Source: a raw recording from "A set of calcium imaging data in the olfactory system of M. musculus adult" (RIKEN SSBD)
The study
The authors use in vivo two-photon GCaMP imaging at several levels of the adult mouse olfactory system, from sensory neurons to mitral/tufted cells, and compare activity during nasal airflow and during odors at several dilutions. Narrow strips are scanned at about 28 Hz to follow single sniff cycles.

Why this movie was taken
It is one trial of an odor series, here butyric acid 1:100 (read from the file label) for 12 s, in a tracheotomized mouse with artificial sniffing, one cycle per 0.6 s (inferred). GCaMP3 (brighter when calcium rises) is in mitral/tufted cells, inferred to be dendrites in glomeruli. Stimulus and sniff times were not recorded; odor onset near 55 s is inferred from other trials of the series. Both panels show the same 453 x 24 µm strip, 0.66 µm per pixel. Top: fluorescence. Bottom: dF/F against the 48-53 s mean (black no change; red, yellow, white increases; blue, cyan decreases), blurred by 4 µm. Frames are 0.103 s apart, each the mean of 3 scans, covering 48.0-75.8 s of 81 s. Motion and bleaching are uncorrected; detector offset is not subtracted.

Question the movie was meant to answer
Does the signal change around the odor period or with the sniff cycle, and if so where along the strip, when and in which direction?

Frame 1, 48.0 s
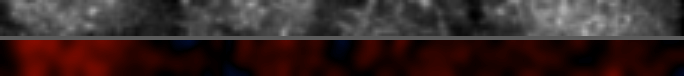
The strip crosses the input layer of the olfactory bulb, where mitral and tufted cells receive odor signals. Four textured GCaMP3-bright patches separated by darker gaps are probably neighbouring glomeruli, each filled by the branching dendritic tufts of its own mitral/tufted cells; I will number them one to four, starting from the end where dF/F is now highest. From other work, sensory neurons expressing one receptor type converge on a glomerulus and release glutamate onto these tufts, while periglomerular and short-axon cells, unlabelled here, supply inhibition. Some sensory neurons also respond to the pressure of airflow, so calcium can follow sniffing without any odor. The experiment asks whether butyric acid adds to, reshapes or suppresses that rhythm, and in which glomeruli.

Odor should still be absent, so this is the airflow-only state. Calcium in glomerulus one stands modestly and fairly evenly above its own 48-53 s average, while the others lie close to theirs, with faint patchy rises. A lift filling one tuft field fits a shared input, perhaps one phase of an artificial sniff, but one frame cannot separate this from spontaneous activity, slow drift or small tissue movement. Repetition every 0.6 s, about six frames, would favour sniff coupling.

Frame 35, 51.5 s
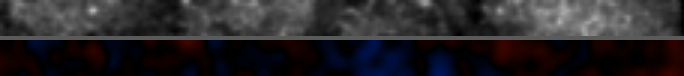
The mitral/tufted tufts of all four glomeruli already pulse at the pace of the artificial sniff, before odor is expected. Calcium peaks about every 0.6 s (48.0-48.1, 48.6, 49.2, 49.9, 50.5 and about 51.0-51.1 s) almost together along the strip, and at 51.5 s it is climbing again. The lift in glomerulus one at 48.0 s was therefore the top of one cycle. The dendritic texture does not move with the rhythm, so these are real calcium pulses. The tracheotomy separates nasal airflow from the animal's own breathing, and in other work about half of sensory neurons respond to mechanical stimulation [PMC12506969], so airflow-driven glutamate release is the likeliest cause. GCaMP3's decay constant of about 150 ms [PMC4429559] lets it follow, while rounding the pulses.

Glomerulus one pulses most in the part away from two, swinging about 12% from trough to peak against roughly 6-10% in the others; its dimmer flank facing two hardly pulses. Receptor types may differ in airflow sensitivity. Each shared dip is the trough of a cycle, so I read no inhibition or bleaching into them, apart from at most a small slow ebb in one.

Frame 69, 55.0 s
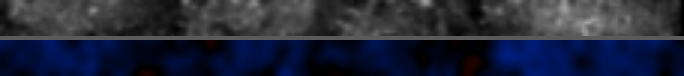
The mitral/tufted tufts keep the airflow rhythm, with no odor-like rise by the expected onset. Calcium peaks in all four glomeruli near 51.6, 52.2, 52.8 and 53.4 s and again near 54.1 and 54.7 s, then reaches a trough at 55.0 s. Averaged over whole cycles from 54.2 s, one and three lie within 1% of their pre-odor mean, two is about 1.5% low and four 2-3% low. The low at 55.0 s is thus the trough of a sniff, about 4-8% down, and no inhibition precedes the odor. The steady rhythm is the pre-odor reference for what follows: a response must exceed these pulses or break their timing.

The sharp changes at 53.5-53.9 s are not a calcium burst: the whole dendritic texture shifts by up to about 2 µm, and gains lie beside losses. The tissue moved for about 0.5 s, perhaps with a body movement, and is back in place by 54.1 s. The calcium pulses carry on through and after it, so they do not depend on this movement.

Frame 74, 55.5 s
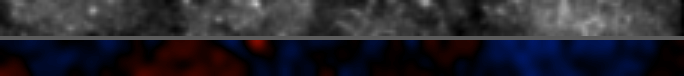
The mitral/tufted tufts complete one more airflow pulse, and glomerulus two then breaks step. The outer part of one climbs from 6% below its average at 55.0 s to 7% above at 55.2 s and is slightly low again at 55.5 s. Three follows with a smaller swing, while four rises only to about its average before falling. This matches the earlier cycles in size and timing, so airflow alone explains it, and the texture holds its place.

Two peaks only weakly, dips at 55.4 s, then gains at 55.5 s in its part facing one, in the gap beside it, in one's flank facing two and at one bright edge spot. In the earlier cycles two was still low at this phase together with the others. An early upturn could be the first odor-driven glutamate release in the new inhalation, but the gain is only a few per cent in a single frame, and no sustained response has begun.

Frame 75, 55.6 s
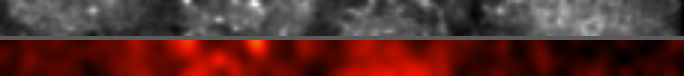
The tufts of glomeruli two and three take up calcium abruptly, probably the start of the butyric acid response. Within one 0.1 s frame, three goes from about baseline to a clear, fairly even rise across its tuft. Two builds on its gain at 55.5 s, which now looks like the leading edge of this response, and is strongest at a few bright spots, perhaps dendrites with larger calcium entry. The texture holds its place, unlike at 53.8 s, so real calcium entry is likelier than movement.

Glomerulus one rises only modestly, and four merely returns from low to near baseline. Part of the step is therefore shared, and could be airflow input, scattered light or slight focal movement; two and three exceed it. That difference would fit stronger receptor input to two and three, probably glutamate release from odor-activated sensory neurons. One frame cannot yet separate a sustained odor response from a strong single sniff.

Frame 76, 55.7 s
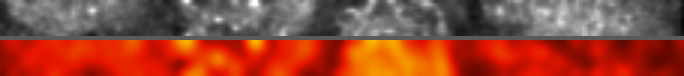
Calcium entry now spreads to the mitral/tufted tufts of all four glomeruli, still unequally. Three leads, climbing within 0.1 s to about 50% above baseline, a rise that fills its tuft and stops fairly sharply at its borders, as expected if the dendrites of one glomerulus share one receptor input. Two reaches about 35% but stays patchy, highest at the same few spots as at 55.6 s. One rises broadly to about 30%, and four to about 20%, most clearly in its dim edge facing three.

Four's apparent indifference at 55.6 s was therefore a later start, not a lack of response. Later arrival or slower recruitment of its receptor input would delay it, and weaker input is also possible; out-of-focus light could add to the gains in dim edges and gaps. The texture stays in place and brightens, favouring calcium over movement. The rise falls where the next airflow pulse was due, about 0.6 s after glomerulus one's last peak, but already exceeds any earlier pulse several times over. Odor probably entered with this inhalation, riding on the airflow.

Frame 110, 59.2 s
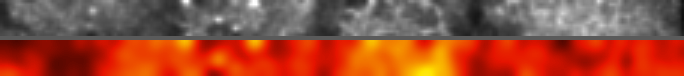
The mitral/tufted tufts of all four glomeruli reach their peak and then partly let go of their calcium while odor is presumably still present, pulsing at every sniff. The strongest pulse is the second, at 56.4-56.5 s: three reaches about 117% above baseline, two 75%, the outer part of one 63% and four nearly 70%. Further pulses peak near 57.0, 57.6, 58.3 and 58.9 s, and 59.2 s is the trough after the last. In three they swing about 25%, roughly three times the airflow pulses before odor; in the outer part of one they stay about as large as before, simply lifted onto a higher level.

Averaged over each cycle, calcium falls between 56.5 and 59.2 s from about 104 to 69% in three, 68 to 38% in two and 57 to 25% in the outer part of one. This is far slower than GCaMP3's decay, so input is weakening. Sensory adaptation is likely, since in other work the loss of glomerular response after prolonged odor was mainly peripheral [PMC4585128]; periglomerular inhibition could add.

One's dim flank facing two keeps far more of its rise (64 to 47%) than the outer part. My "glomerulus one" may therefore include two differently driven units, though out-of-focus light counts more in a dim flank.

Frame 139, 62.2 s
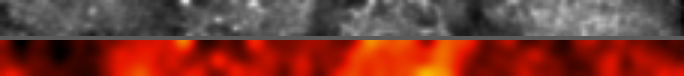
The mitral/tufted tufts pulse with every sniff on a slowly weakening butyric acid response. Calcium peaks in all four glomeruli near 59.4, 60.0, 60.6, 61.2 and 61.8 s and is at a trough by 62.2 s. Three swings most, by roughly 25%, between about 80% at its peaks and 40-60% in its troughs. Each inhalation probably renews glutamate release, and calcium is partly cleared before the next. The texture stays in place, and glomeruli of different brightness pulse at the same pace, so movement is an unlikely cause.

Beneath the pulses, calcium averaged over each cycle keeps falling, but more slowly than in the first three seconds: from 59.2 to 62.2 s three goes from about 69 to 54%, two from 38 to 28%, four from 35 to 21% and the outer part of one from 25 to 16%. A decline that slows like this fits adaptation of the sensory neurons or a growing, then settling, inhibition; bleaching alone would not differ this much between glomeruli.

One's flank facing two stays near 34% and pulses weakly, while the outer part nearly empties in each trough, strengthening the case for two differently driven units.

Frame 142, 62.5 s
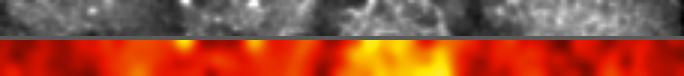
The mitral/tufted tufts refill with calcium within about 0.3 s, the upswing of one more sniff. Three climbs from about 41 to 66% above baseline and two from 21 to 35%, brightest at its usual spots; the outer part of one goes from 8 to 23%. The texture stays in place, favouring calcium entry over movement, and the speed suits a fresh inhalation renewing receptor glutamate release.

The glomeruli do not rise together. Two is already at its top by 62.4 s, three and one peak at 62.5 s, and four, flat until 62.3 s, is still climbing at 62.5 s. The same order opened the response at 55.6-55.7 s, while the airflow pulses before odor were nearly in step, so the stagger probably comes from odor: receptor types differ in how soon odor drives them within an inhalation. In other work, odor-linked glutamate input to these dendrites also differs in latency between glomeruli [PMC8059884].

One's flank facing two gains proportionally less than its outer part, again suggesting separate drive.

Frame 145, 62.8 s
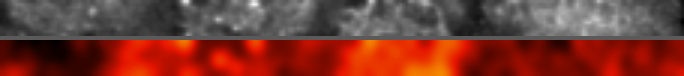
The mitral/tufted tufts now give back the calcium they gained by 62.5 s, completing one sniff cycle of 0.6 s from the trough at 62.2 s. Three drops from about 66 to 40% above baseline, yet remains clearly the strongest. Two falls from 35 to 22% but keeps its bright spots raised. Four still edges up at 62.6 s and dims only from 62.7 s, so it trails on the way down as well as up.

The outer part of one empties to about 8% while its flank facing two stays near 29%, so the two differ again. Pulsed receptor input explains this: glutamate release wanes between inhalations, perhaps helped by periglomerular inhibition, and three keeps a raised floor because its drive has not been cleared before the next inhalation. The fall takes about 0.3 s, which GCaMP3 can follow, and the texture holds its place.

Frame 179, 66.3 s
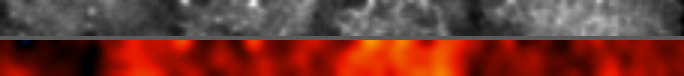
The mitral/tufted tufts settle into a nearly steady odor response, with butyric acid presumably still present until about 67 s. Calcium pulses each sniff, peaking near 63.1, 63.7, 64.2, 64.8, 65.4 and 66.1 s. Averaged over a cycle it falls only slightly between 62.2 and 65.2 s: three from about 54 to 49% above baseline, two from 28 to 25% and the outer part of one from 16 to 11%. Adaptation or inhibition, if responsible for the earlier decline, has largely run its course, so each inhalation now replaces nearly all the calcium cleared since the last.

Three still swings over 20% in each cycle, far more than with airflow alone, whereas the outer part of one swings about 10%, no more than before odor. One's outer part therefore follows mostly the airflow by now, while three follows odor delivered by it. Two's central bright spots dim in each trough and return with each peak, so those dendrites join the rhythm. The dendritic texture holds, with less than 1 µm of slow drift.

One's flank facing two remains near 32%, well above the outer part.

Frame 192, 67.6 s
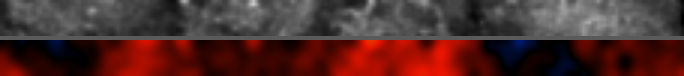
The mitral/tufted tufts pulse twice more, then glomeruli three and two lose calcium around the expected end of butyric acid. Three peaks at 66.7 and 67.3 s, at about 58 and 50% above baseline, and at 67.6 s it has already sunk to 24%, below its usual trough of just over 30%. Two follows, to 8% where its trough was 12%. The outer part of one is also at a trough, but at 3%, no deeper than in the preceding cycles.

The deeper low in three and two is thus more than another trough. It comes 12 s after the first strong rise, so odor-driven glutamate release is probably ending, while the airflow part of the rhythm in one is untouched. Three and one's flank remain raised, through lingering input or slow clearance. Four's edge facing three sinks to about baseline, with patches just below it; withdrawal of odor drive in a sniff trough can explain that without inhibition. The texture holds its place.

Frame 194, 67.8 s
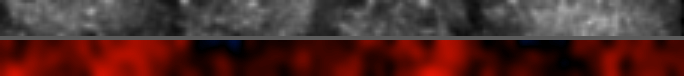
The glomeruli part ways around the expected odor end: three's mitral/tufted tufts keep losing calcium while the outer part of one regains it. Three falls over 0.2 s from about 24 to 13% above baseline, most in its half facing two, leaving its side toward four clearly raised. Two sinks to about 5%, dipping slightly below baseline near its edge facing one. Meanwhile, one's outer part climbs from 3 to 14%, about half a second after its last peak, the next airflow pulse nearly on schedule. Four gains a little as well, its edge facing three returning to about 5%.

Through more than ten seconds of odor, three and two rose within about 0.1 s of one in every cycle, so a mere phase lag is unlikely. Three and two are missing odor-driven glutamate release, while airflow still excites one and, weakly, four. Some fine bright dendrites in two and three fade as they dim, as expected if odor-driven calcium had lit them.

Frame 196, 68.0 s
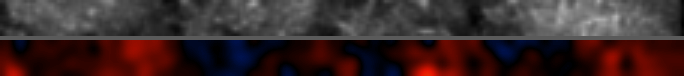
Calcium drains from most of the mitral/tufted tufts over 0.2 s, ending the brief lift in glomerulus one. One's outer part sinks from 14 to about 5% above baseline, while its flank facing two stays raised at about 13%. With the peaks at 66.7 and 67.3 s, the 67.8 s lift makes three pulses 0.5-0.6 s apart, so one still follows the artificial sniff.

Two and three skipped that lift and keep falling, which supports the loss of odor-driven glutamate release over a phase lag. Two reaches baseline, slightly below it in its part facing one, and three falls to baseline in its middle, patchily below it, keeping a raised spot toward four. The drop from three's last odor peak to baseline takes about 0.7 s, longer than GCaMP3's decay, so odor probably clears from the nose or receptors over about one sniff. Values this close to baseline do not yet show inhibition.

Four peaks at 67.9 s and is falling again, its edge facing three back near baseline, so its lows here are sniff troughs on a fading odor response.

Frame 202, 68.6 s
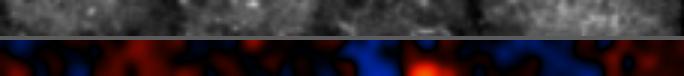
Airflow keeps glomerulus one pulsing and two rejoins it, while the middle of three sinks below baseline without a pulse. One's mitral/tufted tufts stay near baseline at 68.1-68.2 s, rise to 9% at 68.4 s and are back by 68.6 s. That peak follows the 67.8 s lift by 0.6 s, as rhythmic airflow drive predicts. Two climbs from -2 to 6% in the same cycle, with a small edge spot brightening most, so its skipped pulse did not mean lasting loss of sniff input. Four and its edge facing three rise in the same cycle, the edge only up to baseline.

Three's middle instead falls steadily from baseline to about 8% below it. Loss of odor-driven glutamate release would return it to its airflow-only rhythm; going lower and staying flat means that its airflow-driven input has also dropped out, through adapted sensory neurons or inhibition. Bleaching would not choose this part of one glomerulus, and the coarse texture is in place.

Three's spot toward four does the opposite, brightening from about 19% at 68.0 s to 33% at 68.4 s while the tuft around it darkens. It is perhaps a separately active dendrite whose calcium outlasts the odor.

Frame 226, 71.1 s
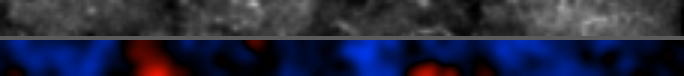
The mitral/tufted tufts go on pulsing with airflow in glomeruli one and two for about four seconds after the expected odor end, while part of three and the adjoining edge of four stay depressed. One's outer part peaks near 69.0, 69.7, 70.3 and 70.9 s, swinging about 10-12%, as before odor; 71.1 s is a trough. Two and its bright edge spot pulse with it, and four more weakly. Three as a whole swings only 2-3%, against 7-10% before odor, so it has lost most of its airflow response.

Three's part facing two deepens from 8 to 14% below baseline and four's edge to about 10% below, while two averages near baseline and one's outer part about 5% low. Bleaching or drift may supply the small shared fall but not these local deficits, which also follow butyric acid in other trials of the series. Loss of the airflow pulse suggests weaker receptor input: adaptation after strong odor could quiet it, since mechanical responses use the odor pathway [PMC12506969]. In other work suppressed mitral/tufted calcium nearly always came with suppressed glutamate [PMC8059884], though inhibition at the receptor terminals would look the same.

One's flank facing two holds about 8% and stops well short of the outer part's fall. GCaMP3 clears in a fraction of a second, so calcium or input lingers there, supporting a separately driven unit. Three's spot toward four weakens to about 10%.

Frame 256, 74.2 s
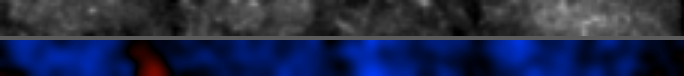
Glomeruli one and two still take up and release calcium with each sniff, about seven seconds after the expected odor end. Their mitral/tufted tufts peak near 71.4, 72.0-72.1, 72.6, 73.2 and 73.9 s and are at a trough by 74.2 s, when one's outer part is about 12% and two 9% below baseline. Four follows with a smaller swing. Continuing airflow drive explains all of these. Two's edge spot pulses most.

Three's part facing two stays flat at 12-16% below baseline, with hardly any pulse, so its airflow-driven input has not returned. Four's edge eases in each pulse but stays low. One and two now average a few per cent low, which may be bleaching or drift; that common loss is too small to account for three.

Three's spot toward four fades gradually from about 15% at 71.4 s to baseline by about 73 s, and its fine dendrites vanish with it. The rest of the texture holds its place, so a slow end to calcium in that dendrite is likelier than movement out of the strip. One's flank facing two also lets go slowly, from about 7% to baseline on average, with a brighter core remaining.

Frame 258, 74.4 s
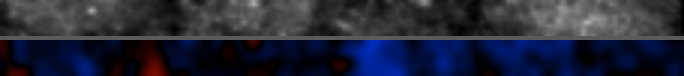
The mitral/tufted tufts of glomeruli one and two begin refilling with calcium within 0.2 s, on the upswing of the next sniff. One's outer part climbs from about 12 to 4% below baseline, with its outer edge just above it. Two goes from 9 to 2% low, and its edge spot returns to baseline. A fresh inhalation driving airflow-sensitive receptor input would act this quickly, and bleaching cannot reverse. The coarse texture holds its place, but a rise this small could include slight focal movement.

Four's low edge eases from 12 to 7% below baseline in the same upswing, so airflow still reaches it. Three's part facing two recovers by only about 3%, from 15% below, which fits lost airflow drive there rather than a trough of the rhythm. One's flank facing two gains about 3%, far less than the outer part, as it did before odor, so weak airflow coupling is a lasting property of that region.

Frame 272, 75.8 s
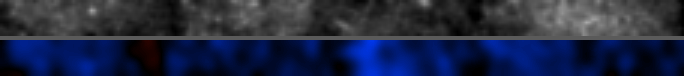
Mitral/tufted tufts in glomerulus one keep pulsing almost nine seconds after the expected odor end, from a slightly lower level. Calcium in the outer part empties by 74.8 s, partly recovers at 75.1 s, empties most deeply at 75.3 s, to about 14% below baseline, refills to about 4% below by 75.6-75.7 s and is low again at 75.8 s. With the 74.5 s high, the peaks lie about 0.6 s apart, the presumed sniff. Two follows more weakly, as do four and its edge facing three, so airflow probably reaches all three. The texture holds its place.

Three's part facing two stays flat at about 15% below baseline, twice the shared loss elsewhere or more in two and most of four. The shared part may be bleaching; the rest points to lasting loss of receptor input or to inhibition. One's flank facing two has only just returned to baseline, roughly eight seconds after odor, so the odor effect there outlived that in the outer part.

Overall, butyric acid added a sustained, unequal rise, strongest in three, onto a sniff rhythm that was present before it and outlasted it everywhere except in three.

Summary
In glomeruli, mitral/tufted tufts receive glutamate from sensory neurons, many of which respond to mechanical stimulation as well as odor [PMC12506969]. In this movie, calcium in four presumed glomeruli pulses every 0.6 s from the first frame, nearly in step, by about 6-13% from trough to peak and most in glomerulus one. A brief tissue movement at 53.5-53.9 s interrupts the view, not the rhythm.

From 55.5-55.6 s calcium rises on a fresh upswing of this rhythm, first in two, then three, with four last. It peaks at 56.4-56.5 s, at about 117% in three and 60-80% in the others. The cycle average then falls quickly for some three seconds and slowly afterwards, while pulses continue; three's swing about 25%, three times their size before odor. Adaptation of sensory neurons, perhaps with periglomerular inhibition, probably explains the decline. From 67.6 to 68.2 s the odor response collapses in two and three, while one keeps its airflow pulse. One, two and, more weakly, four pulse to the end. Three hardly pulses, and its part facing two sinks to about 15% below baseline. One's flank facing two stays raised for several seconds.

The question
Yes for both, with inferred stimulus times. Calcium increases along the whole strip from 55.5-55.7 s, most in glomerulus three, and falls at 67.6-68.2 s, about 12 s after it began. The 55.7 s and 62.8 s frames, against 55.5 s and 68.6 s, show this. Three other trials of the same odor show the same rise, decline and end; there is no blank trial, so butyric acid itself is likely but not isolated.

Sniff coupling is clear: a 0.60 s period dominates all four glomeruli before and during odor, and one, two and four after it, in every trial. The odor rise starts 0.36-0.40 s after the preceding airflow peak in all four trials, although its clock time differs. Tissue movement does not explain the pulses. Without a sniff record, the phase relative to inhalation remains unknown. After odor, decreases in three's part facing two and four's edge recur in every trial and exceed the shared loss that bleaching or drift could give.

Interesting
1. Odor changes timing within the sniff. Before odor, two and four peak within about 10 ms of each other; during odor two leads four by about 80-90 ms, in all four trials. Receptor affinity or odor access could set this latency. Four's response is about as large as two's, so weak drive alone does not explain it. Confidence is moderate to high for the shift, lower for its cause, since indicator kinetics also affect phase. Repeat at several dilutions with sniff times recorded.

2. Airflow and odor weigh differently between glomeruli. The outer part of one swings about as much before, during and after odor, whereas three's swing triples with odor and almost vanishes afterwards. One's outer part may be mainly airflow-driven, its flank a separate odor-driven unit. Confidence is moderate to high for the difference. Vary airflow without odor, and image sensory terminals in the same glomeruli.

3. Three loses both its baseline calcium and its airflow pulse after odor. Strong odor may leave its sensory neurons adapted, quieting their mechanical response too; inhibition of their terminals or of the tufts could do the same. In other work suppressed mitral/tufted calcium nearly always came with suppressed glutamate [PMC8059884]. Confidence is moderate that the loss is real, low for the mechanism. Image glutamate in three after odor, with a blank trial and a calcium-insensitive dye, then block GABA receptors locally.

